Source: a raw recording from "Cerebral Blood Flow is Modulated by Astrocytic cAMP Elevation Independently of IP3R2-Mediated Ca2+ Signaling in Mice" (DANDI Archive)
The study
The authors ask whether a rise in astrocyte cAMP changes blood vessel diameter in mouse cortex, and whether this needs calcium release through the IP3 receptor type 2 (IP3R2). Cortical astrocytes express bPAC, a bacterial enzyme that makes cAMP under blue light, delivered by AAV.

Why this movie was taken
It is one of many recordings comparing IP3R2 knockouts with wild types; it was not chosen for what it shows and may be uneventful. An awake male knockout, about 15 weeks old, received one blue pulse at 18.9-19.9 s; an even flash then is light leaking into the camera. Somatosensory cortex is seen from above with a one-photon macroscope. Left: Pink Flamindo fluorescence in astrocytes, brighter as cAMP rises; vessels are dark, cells unresolved. Right: smoothed change from the first 18 s, mid-grey none, black -12%, white +12%. The clip is an excerpt, 0-119.2 s, 150 frames 0.8 s apart, each averaging 4 raw frames (5 Hz), downsized, fixed contrast. Motion and bleaching are uncorrected; blood volume, movement and bleaching also alter brightness. Scale not recorded; orientation may be rotated or mirrored.

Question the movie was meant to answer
Without IP3R2, does the astrocyte cAMP signal or the appearance of the vessels change after the blue pulse, and if so when, where and in which direction?

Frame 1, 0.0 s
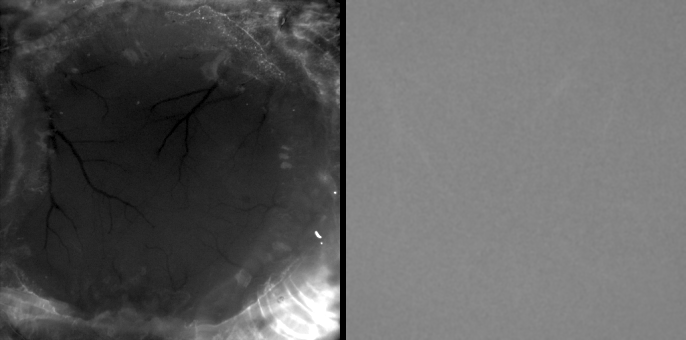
Astrocytes in the somatosensory cortex of this awake mouse are at rest, before any blue light. Their fine processes tile the tissue, and their endfeet wrap arterioles, capillaries and venules, placing them between neurons and blood supply. Pink Flamindo in these cells gives the diffuse glow inside the window; single astrocytes are unresolved, so each point pools many cells. Branching surface vessels stand out dark, largely because haemoglobin absorbs light, and they taper from the window's margin toward its centre. I cannot securely tell arteries from veins here.

Astrocytes normally raise cAMP through Gs-coupled receptors, such as those for noradrenaline or adenosine. The bPAC pulse will bypass those receptors and make cAMP directly. Much of astrocytes' store-released calcium, especially in the soma, is known to depend on IP3R2, so this knockout tests whether cAMP can still build up and alter vessel tone without that route.

The change map is almost uniform, so cAMP shows no local hot spot. Faint pale streaks along some vessels probably reflect slight brain movement or a small difference in vessel calibre or blood content from the 18 s average. Because more blood absorbs more light, a later dimming need not mean falling cAMP.

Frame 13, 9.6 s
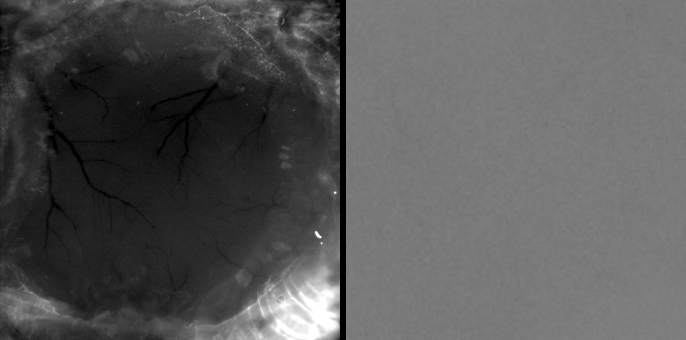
The astrocytes remain at rest, with no sustained or local change in Pink Flamindo to suggest a spontaneous rise in cAMP. Fluorescence across the cortex flickers by about a percent and ends slightly lower than it began. Such an even, small shift probably reflects bleaching or fluctuating blood volume rather than astrocytes losing cAMP together.

The surface vessels keep the same branching pattern and show no lasting change in width. Faint dark traces appear along the long vertical vessel at 1.6 s and along its oblique neighbour at 6.4 s, then fade by the next frames shown. The oblique trace lies near one of the pale streaks at the start, so its sign has reversed within seconds. Small brain movements in an awake mouse could do this, as could brief changes in vessel calibre or blood content; these frames cannot separate them. Any vascular response to the pulse must therefore outlast or exceed this background.

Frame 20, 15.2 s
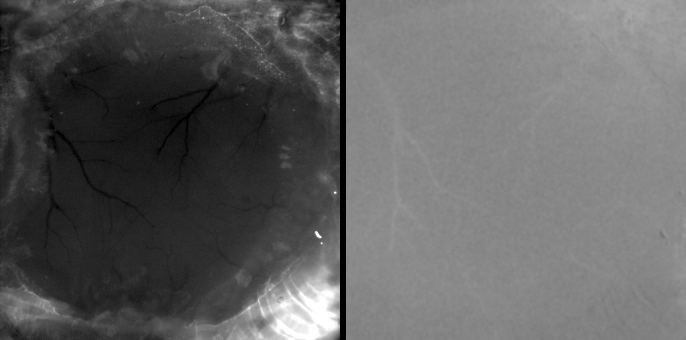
The animal probably moves at 15.2 s, more than three seconds before the blue pulse, so bPAC cannot be responsible. Until 14.4 s the astrocytes stay at rest, with Pink Flamindo only flickering. Then, within one frame, fluorescence rises by roughly one to two percent across the field, most toward the upper right margin, and the main surface vessels turn paler along their branches.

The brightening extends beyond the cortical window, and fixed features at its edge, including the bright speck and curved lines at lower right, leave faint displacement patterns. That favours brain movement or a focus shift over a cAMP rise, since defocus also makes dark vessels look paler. Less blood or slight constriction could add to the vessel traces, but no clear narrowing is visible. Movement in awake mice is known to release noradrenaline, which can raise astrocyte cAMP, but this change is too abrupt and widespread to assign to that. Whether it persists into the pulse matters for the baseline.

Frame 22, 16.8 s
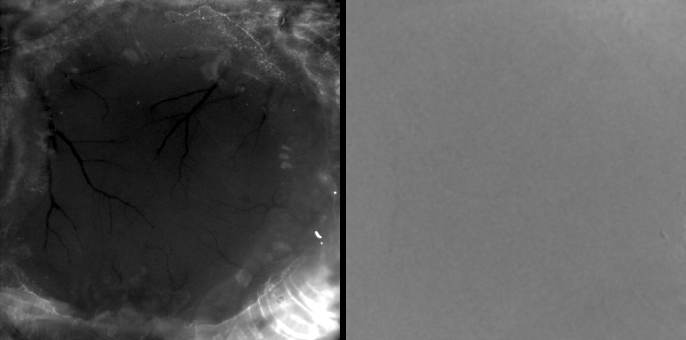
The transient before the pulse is over, and the astrocytes are back near rest about two seconds before the blue light arrives. Pink Flamindo stays slightly raised at 16.0 s, then falls to about a percent or less below its average over most of the cortex by 16.8 s. The pale traces along the main surface vessels fade in parallel, leaving only a hint of darkening beside the long vertical vessel, and no vessel has clearly changed width.

Such a quick reversal supports brief brain movement or a focus shift. Astrocyte cAMP, cleared by phosphodiesterases, would probably take longer to rise and fall, and would not by itself explain pale vessels that fade together with the rest. The small undershoot could be bleaching or slightly more blood absorbing light after movement; it need not mean that cAMP fell. The baseline is therefore nearly flat but wavers by one to two percent, which sets the bar for any bPAC response.

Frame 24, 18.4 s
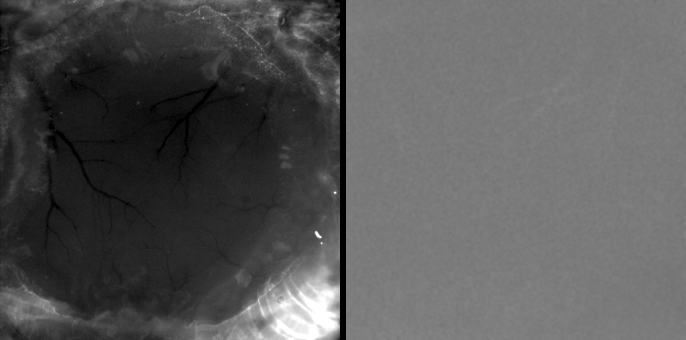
The astrocytes are still at rest as the pulse approaches, with no sign of a cAMP build-up. Pink Flamindo sits about a percent below its average at 17.6 s and recovers slightly by 18.4 s, staying within the earlier flicker. The brighter patch left at the upper right margin after the movement has gone by 17.6 s, so the transient does not carry into the pulse as a visible offset. No even flash has appeared, so blue light has not visibly reached the camera.

The branches of the upper central vessel tree turn faintly pale at 18.4 s, without clear narrowing. This is probably slight brain movement or a small fluctuation in blood content, as in earlier frames, and bPAC is an unlikely cause this early. Pale traces along this tree soon after the pulse should therefore not be read as constriction unless they strengthen and persist.

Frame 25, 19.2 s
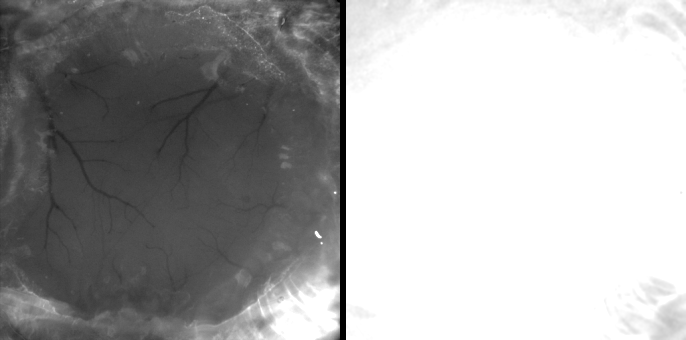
The astrocytes are now under the blue light, so bPAC should be starting to make cAMP from ATP, but this frame cannot show it. The whole field brightens within one frame and the change map exceeds its +12% limit almost everywhere, including tissue outside the window. That is the expected light leak, far too abrupt and widespread to read as Pink Flamindo responding to cAMP. The map falls short of its limit mainly over already bright margin tissue, as expected when light is simply added to the signal.

The surface vessels keep their branching pattern with no clear change in width. They look greyer, and fine branches easier to see, because of the extra light, not because they lost blood or dilated.

From other work, bPAC activates quickly and stays active for several seconds after the light ends, so cAMP could keep accumulating beyond the pulse. The first usable evidence will be whatever outlasts the flash.

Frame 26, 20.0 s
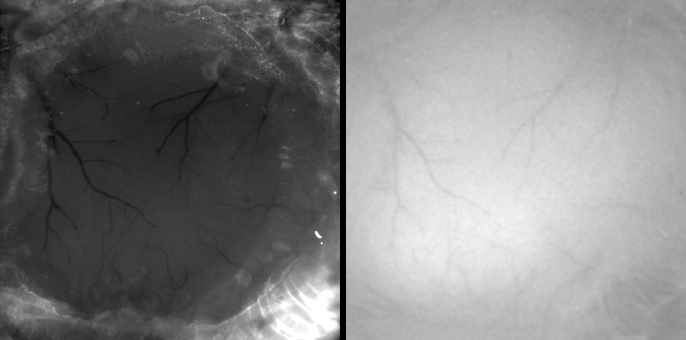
The astrocytes are probably beginning to show the bPAC cAMP rise, but this averaged frame almost certainly still contains the last tenths of a second of blue light. Pink Flamindo appears 9-10% above average in the lower window and about 6% in the upper cortex, well beyond the earlier one to two percent wavering. Yet the margins outside the exposed cortex are also 2-4% brighter, and they have no comparable field of sensor-bearing astrocytes. Part of the excess is therefore leaked light, so its exact size says little about cAMP.

The stronger patch in the lower window could reflect more blue light or more bPAC there. A direct effect of blue light on Pink Flamindo's mApple-based fluorophore could also contribute. Only a signal that persists after the light, and stays within the cortex, would favour cAMP.

The main surface vessels brighten less than the tissue, leaving thin dark traces without clear widening. They also lagged the tissue during the flash itself, by about a percent, as expected if blood absorbs some of the stray light. Vessels also contain no astrocytes to add signal. Slight dilation or extra blood is not needed to explain the traces, though it is not excluded.

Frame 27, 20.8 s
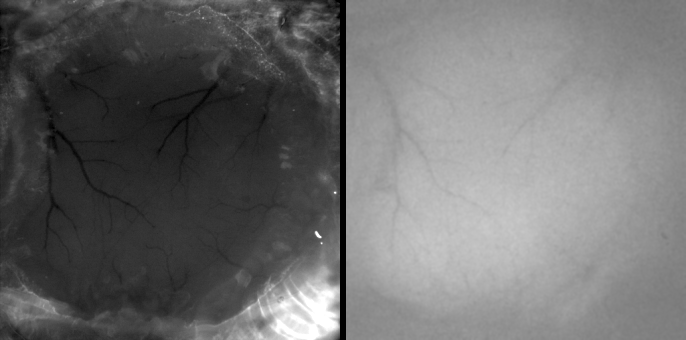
The astrocytes now show a raised Pink Flamindo signal that belongs to the cortex, with the blue light gone. Over the lower cortex it is nearly 6% above average, against 9-10% at 20.0 s, and over the upper cortex a little over 3%. The drop is not cAMP being cleared. The margins outside the exposed cortex fell in the same step, from 2-4% to about baseline, so most of what disappeared was the tail of the blue light. A brief direct effect of blue light on the sensor could be a smaller part: the related mApple-based sensor R-GECO1 brightens after blue light and recovers with a half-life under a second [PMC3586699], whereas Pink Flamindo without bPAC brightened little in cultured cells [PMC5544736].

What remains follows the exposed cortex, strongest in its lower part, which points to sensor-bearing astrocytes rather than stray light. Such a large rise so soon is plausible, because bPAC-driven cAMP responses in neurons peak within one to two seconds of a light flash [PMC8522238]. A slow photoeffect is still possible until the signal has been followed for longer.

The left vessel tree and upper central branch still brighten less than the tissue, while several finer traces weaken. No vessel clearly widens or narrows, so a vascular response is not evident.

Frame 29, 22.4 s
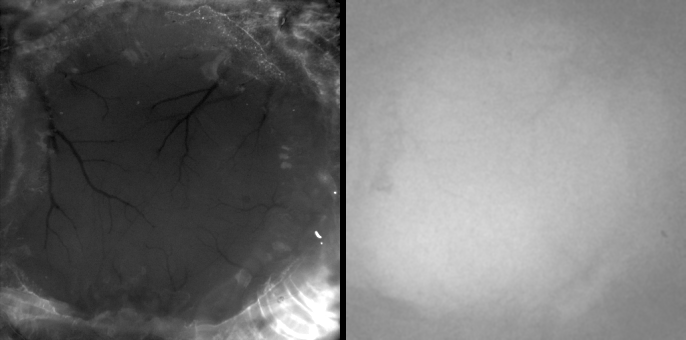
The astrocytes keep their elevated cAMP signal and perhaps add slightly to it, more than two seconds after the light ended. Pink Flamindo over the lower cortex goes from nearly 6% at 20.8 s to about 7.5% at 22.4 s, and over the upper cortex from about 3.4 to 4.2%. The margins outside the cortex also brighten by up to 0.8%, so roughly half of this climb is the shared flicker seen before the pulse. The lower cortex gains about one percent on the upper, which is more than that difference wavered at rest. A small further accumulation of cAMP while bPAC winds down is therefore likely, but not secure.

The stronger evidence for cAMP is that the signal stays up, confined to the exposed cortex, when a sub-second photoeffect should have faded. Its peak in the lower window could reflect local bPAC expression or light dose. If it is cAMP, astrocytes can build it up without IP3R2.

The dark trace along the left vertical vessel is gone by 22.4 s and the oblique one weakens, while the upper central tree still brightens almost a percent less than nearby tissue. Vessels contain no astrocytes, so a remaining dark trace is expected; its fading on the left could be slight movement or a small change in blood content. No vessel clearly changes width, so early dilation is not supported.

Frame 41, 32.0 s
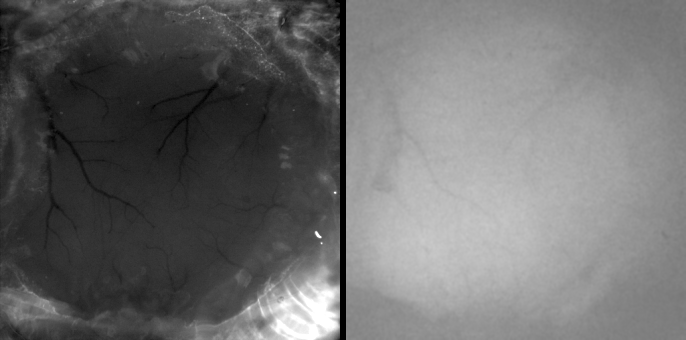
The astrocytes hold their raised Pink Flamindo signal for about 12 s after the light, with only a slow decline. Over the lower left cortex it stays near 7% until about 28 s and is about 6% at 32.0 s, and the pattern stays broad, without spreading as a wave. This persistence, still absent from the margins, strengthens the case that bPAC raised cAMP without IP3R2. Phosphodiesterases could be overtaking waning bPAC activity, but bleaching, slow photorecovery of the sensor or more absorbing blood could also lower the signal.

The left vessel tree repeatedly darkens relative to the tissue, clearly at 28.8 and 32.0 s but weakly at 27.2 and 30.4 s. Both clear episodes coincide with small dips in brightness across the tissue, so fluctuating blood content or slight movement fits better than steady dilation, and no vessel visibly widens. Beneath this coming and going, the upper central tree stays steadily darker than its surroundings. Vessels without astrocytes should indeed lag a cAMP signal for as long as it lasts. Slight dilation remains possible, and nothing here indicates constriction.

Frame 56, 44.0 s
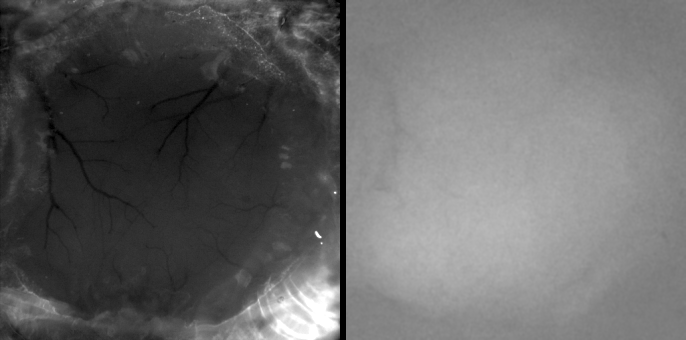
The astrocytes are probably letting cAMP fall slowly, about 24 s after the light. Over the lower left cortex, Pink Flamindo goes from roughly 6% above average to about 4.5% by 44.0 s, with most of the drop after 38 s. The upper cortex is now only about 2% above average, close to the earlier flicker. The whole field dims gradually, as expected if phosphodiesterases outpace a bPAC that is shutting off, with no travelling front. Bleaching, sensor photorecovery or more absorbing blood could give a similar slope, so this is not a clean measure of cAMP clearance.

The left vessel tree still shows no lasting change in width. Its oblique branch darkens at 38.4 and 40.0 s and largely fades by 44.0 s, while its lower vertical branch darkens at 33.6 and 38.4 s. Branches appearing at different times fit small brain shifts better than sustained dilation of the tree. The trunk and adjoining margin stay relatively dark throughout, perhaps because less responding astrocyte tissue lies there, though extra blood cannot be excluded.

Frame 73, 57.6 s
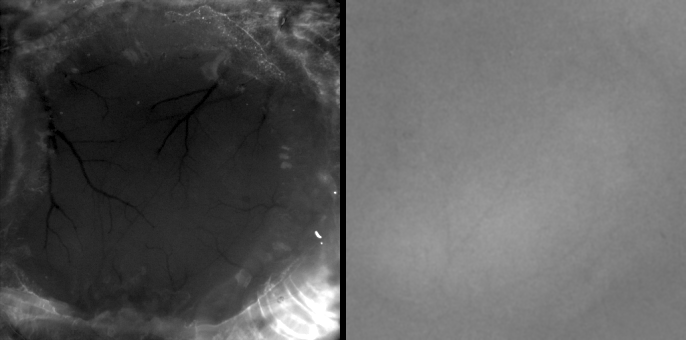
The mouse probably moves at about 55-57 s, and the cortex dims straight afterwards, taking away much of the astrocytes' remaining Pink Flamindo elevation. Over the lower left cortex the signal holds near 4.4% above average until 54.4 s. At 56.0 and 56.8 s the upper right margin brightens by nearly 3% and the window's fixed edge features shift, just as at 15.2 s before the pulse. By 57.6 s the lower cortex is down to just under 2% and the upper cortex is at baseline. Phosphodiesterases could keep lowering cAMP, but a smooth decay should not step down after a plateau, so more absorbing blood or a new brain position after the movement probably causes much of the drop. The lower cortex's excess over the upper also shrinks, from about 2.5 to 1.8%, so some decline in the cAMP signal itself is possible.

The left tree's branches darken at 55.2 s and have mostly faded by 57.6 s, when two finer traces, one vertical and one oblique, darken in the lower cortex. These finer vessels may be filling with blood or dilating slightly after the movement. They are faint and show no measurable widening. So late after the pulse, movement-related blood flow is a simpler cause than bPAC.

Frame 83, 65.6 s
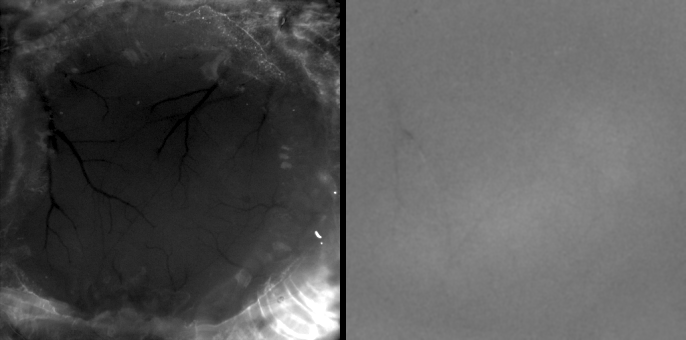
The astrocytes probably keep a small cAMP elevation that changing blood content intermittently masks. Pink Flamindo over the lower cortex recovers from about 2% to 2.6% above baseline at 60.0 s, wavers between about 1.5 and 2.5% until 64.0 s, then dims across the field to about baseline by 65.6 s, leaving only a weak lower central elevation. The drop at 57.6 s was therefore partly reversible, but the plateau near 4% is not regained.

The finer lower-cortex vessels fit a blood contribution. Their vertical and oblique traces fade by 60.0 s and return at 65.6 s, so both appearances coincide with general dimming, as expected if small vessels and the capillary bed fill with more absorbing blood. Each dimming also follows a probable movement: at 64.0 and 64.8 s the upper right margin brightens and the window's edge shifts slightly, as at 56 s. Movement-related blood flow is thus a plausible cause.

The larger vessels give mixed signs: the upper central tree pales at 59.2 s, while the left tree darkens at 61.6 and 65.6 s, most strongly in a new dark patch where its oblique branch leaves the trunk. None visibly changes width, so a sustained bPAC-driven response is not evident.

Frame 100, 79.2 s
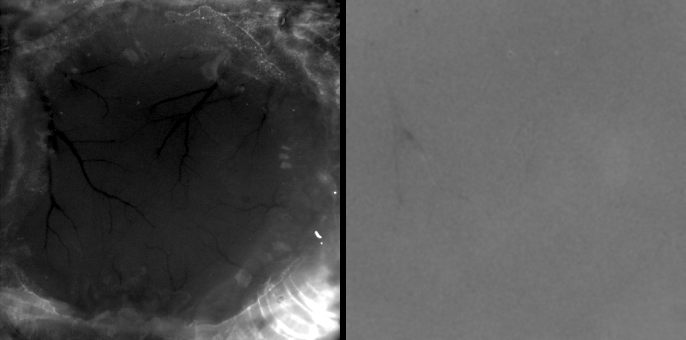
The astrocytes have probably returned close to resting cAMP about a minute after the pulse. Pink Flamindo over the lower cortex dips below baseline at 66.4 s, recovers to about 1% above it at 68.0 s, then drifts down, and by 79.2 s most of the field sits a percent or more below it. More telling, the lower cortex has almost lost its excess over the upper cortex, now less than half a percent, leaving only a faint right-hand patch. Even bleaching or blood-volume change could lower the whole field but should not by itself erase that difference, so phosphodiesterases clearing cAMP, or slow sensor photorecovery, fits better.

The finer lower-cortex traces are clearest at 66.4 s and gone by 68.0 s, so any filling there was brief. The left tree's oblique branch then shows pale and dark stretches side by side at 68.0 and 76.8 s. The left tree sits slightly displaced through this interval while the window's fixed edge does not, so the brain has shifted a little beneath the glass. That explains the paired stretches better than uniform dilation. The dark patch where this branch leaves the trunk persists throughout; the same shift or local extra blood could explain it, but no vessel visibly widens.

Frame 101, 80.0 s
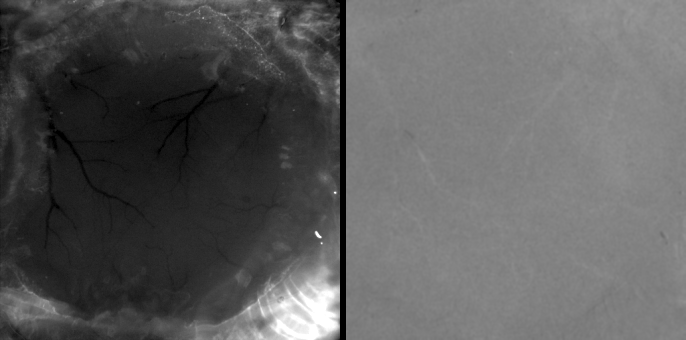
The mouse probably moves again here, about a minute after the pulse, rather than the astrocytes making a new burst of cAMP. Within one frame, Pink Flamindo rises nearly two percent across the whole field, from below baseline to slightly above it, while the upper central vessel tree and the left tree's oblique branch turn pale. The window's fixed edge features shift, and a dark mark appears beside the fixed bright speck at the window's right edge, as displacement would produce. This repeats the pattern at 15.2 s, before any blue light, so it needs no bPAC response. Less blood or slight constriction could add to the paling, but no vessel clearly narrows.

The lower cortex does not regain its excess over the upper cortex, so cAMP near rest still fits. The dark patch where the left oblique branch leaves the trunk weakens along with the general paling of the vessels but does not vanish, so a small lasting shift or local extra blood there remains possible.

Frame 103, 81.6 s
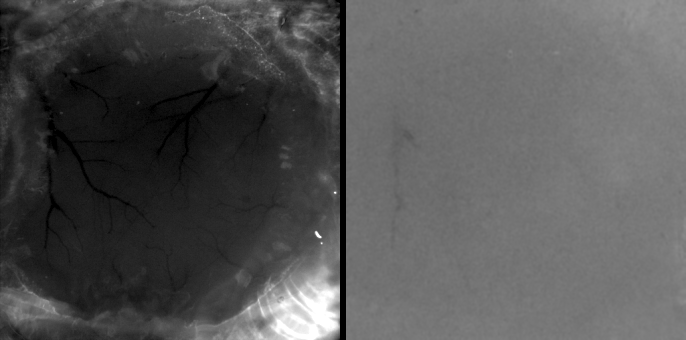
The mouse's brief disturbance ends here, and the cortex swings from slight brightening to dimming without a new astrocyte cAMP response. Pink Flamindo holds near or just above baseline at 80.8 s, then falls to about a percent or more below it across most of the window by 81.6 s, with the upper right margin staying brighter. The pale traces along the upper central tree and the left oblique branch fade over the same interval. This repeats the pre-pulse order at 15.2-16.8 s, so bPAC is not needed, and phosphodiesterases would be unlikely to clear cAMP so abruptly.

The left vertical vessel now darkens along much of its length, and the dark patch at the oblique branch's origin returns to its strength before the movement. More absorbing blood after movement could produce both the dimming and these traces. But the upper central tree shows no matching darkening, and no vessel visibly widens, so a small sideways brain shift remains equally plausible.

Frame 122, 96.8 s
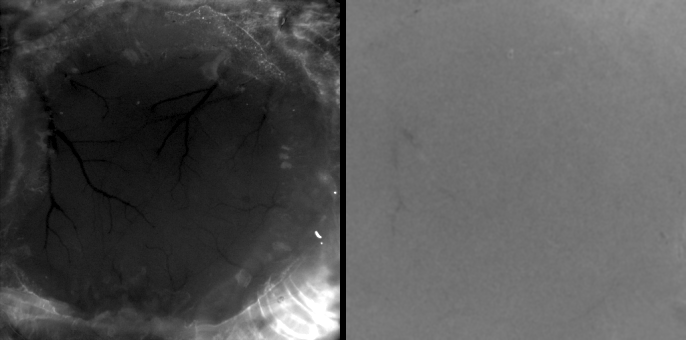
The astrocytes remain close to resting cAMP, while changing blood content probably drives most of the variation. Pink Flamindo stays about half to two percent below baseline, dipping repeatedly near 82.4, 85.6-86.4, 88.8 and 92.0 s with partial recovery between. The lower cortex does not regain a lasting excess, and the faint right-hand patch weakens unevenly, so no second cAMP rise is evident.

At 85.6, 88.8 and 92.0 s, the left tree, upper central tree and a fine right-hand vessel darken together as the tissue dims, and they fade when it recovers, as at 87.2 s. By 96.8 s most traces have weakened again, leaving the patch at the left oblique branch's origin. Because separate trees repeatedly darken together without matching pale edges, brief filling or slight dilation now fits better than the sideways shift I considered equally plausible at 81.6 s. A focus change could still contribute, and no vessel measurably widens. Coming over a minute after the pulse and reversing within seconds, this probably reflects spontaneous blood-flow fluctuation rather than bPAC. From 95.2 to 96.8 s the upper right margin brightens and the window's edge shifts again, so the mouse probably moves once more.

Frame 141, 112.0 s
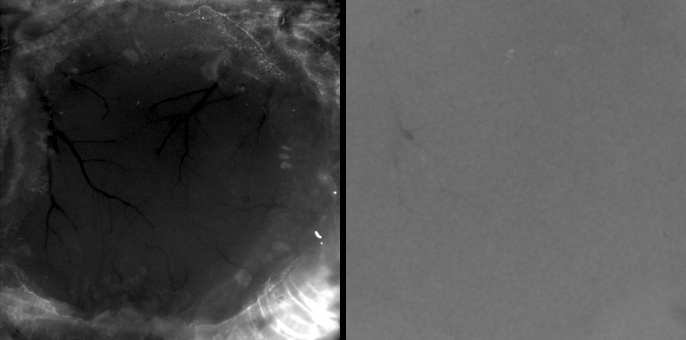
The astrocytes stay near resting cAMP about 90 s after the pulse, with no second bPAC-like rise. Pink Flamindo dips to about two percent below baseline at 97.6 s, just after the probable movement, then stays roughly one to two percent down, recovering slightly at 109.6 s and dipping again just before 112.0 s, while the lower cortex regains no excess. A small, nearly even deficit fits accumulated bleaching plus fluctuating blood absorption better than astrocytes falling below resting cAMP.

The brightening at the upper right margin has gone, and the vessels darken in brief episodes. At 100.8 s the left and upper central trees darken together as the tissue dims, as in the earlier joint episodes, and at 104.0 s the left tree is clearest along its vertical and oblique branches. Much of this fades by 109.6 s, so brief filling is plausible. However, the upper central tree is only faint at 104.0 s, and a pale stretch appears beside the oblique branch at 109.6 s, so slight brain shift also contributes. The patch at that branch's origin persists throughout, consistent with a small lasting shift or local extra blood. No vessel visibly widens or narrows.

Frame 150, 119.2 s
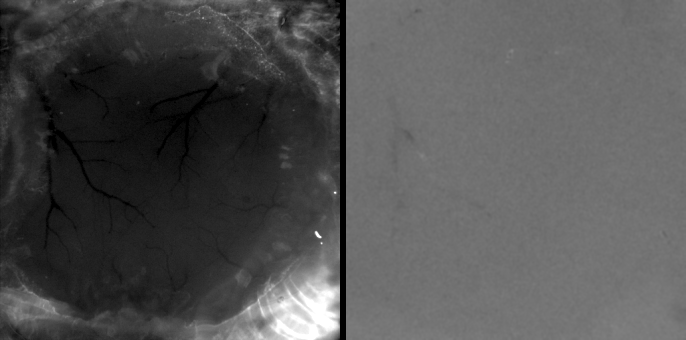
The astrocytes end the excerpt near resting cAMP, about 100 s after the pulse. Pink Flamindo flickers about one to two percent below baseline, and the lower cortex regains no excess.

The left vessel tree darkens as the tissue dims at 113.6 and 116.8 s, fades as it recovers by 114.4 and 118.4 s, and faintly returns at 119.2 s. That pairing fits small swings in blood content, though the upper central tree does not clearly join in and slight movement could contribute. The patch at the oblique branch's origin persists with a pale stretch just downstream, and the left tree remains slightly displaced from where it began, favouring a small lasting shift of the vessel over local extra blood. No vessel measurably widens or narrows.

Overall, this knockout probably raised astrocyte cAMP after bPAC activation, strongest in the lower cortex and fading over about a minute, so IP3R2 seems unnecessary for that step. No vascular response locked to the pulse stands out; the lasting dark patch on the left tree first appeared some 40 s after it and looks more like displacement. Without a matched wild-type comparison or reliable diameters, this recording cannot show that IP3R2 loss prevented a response.

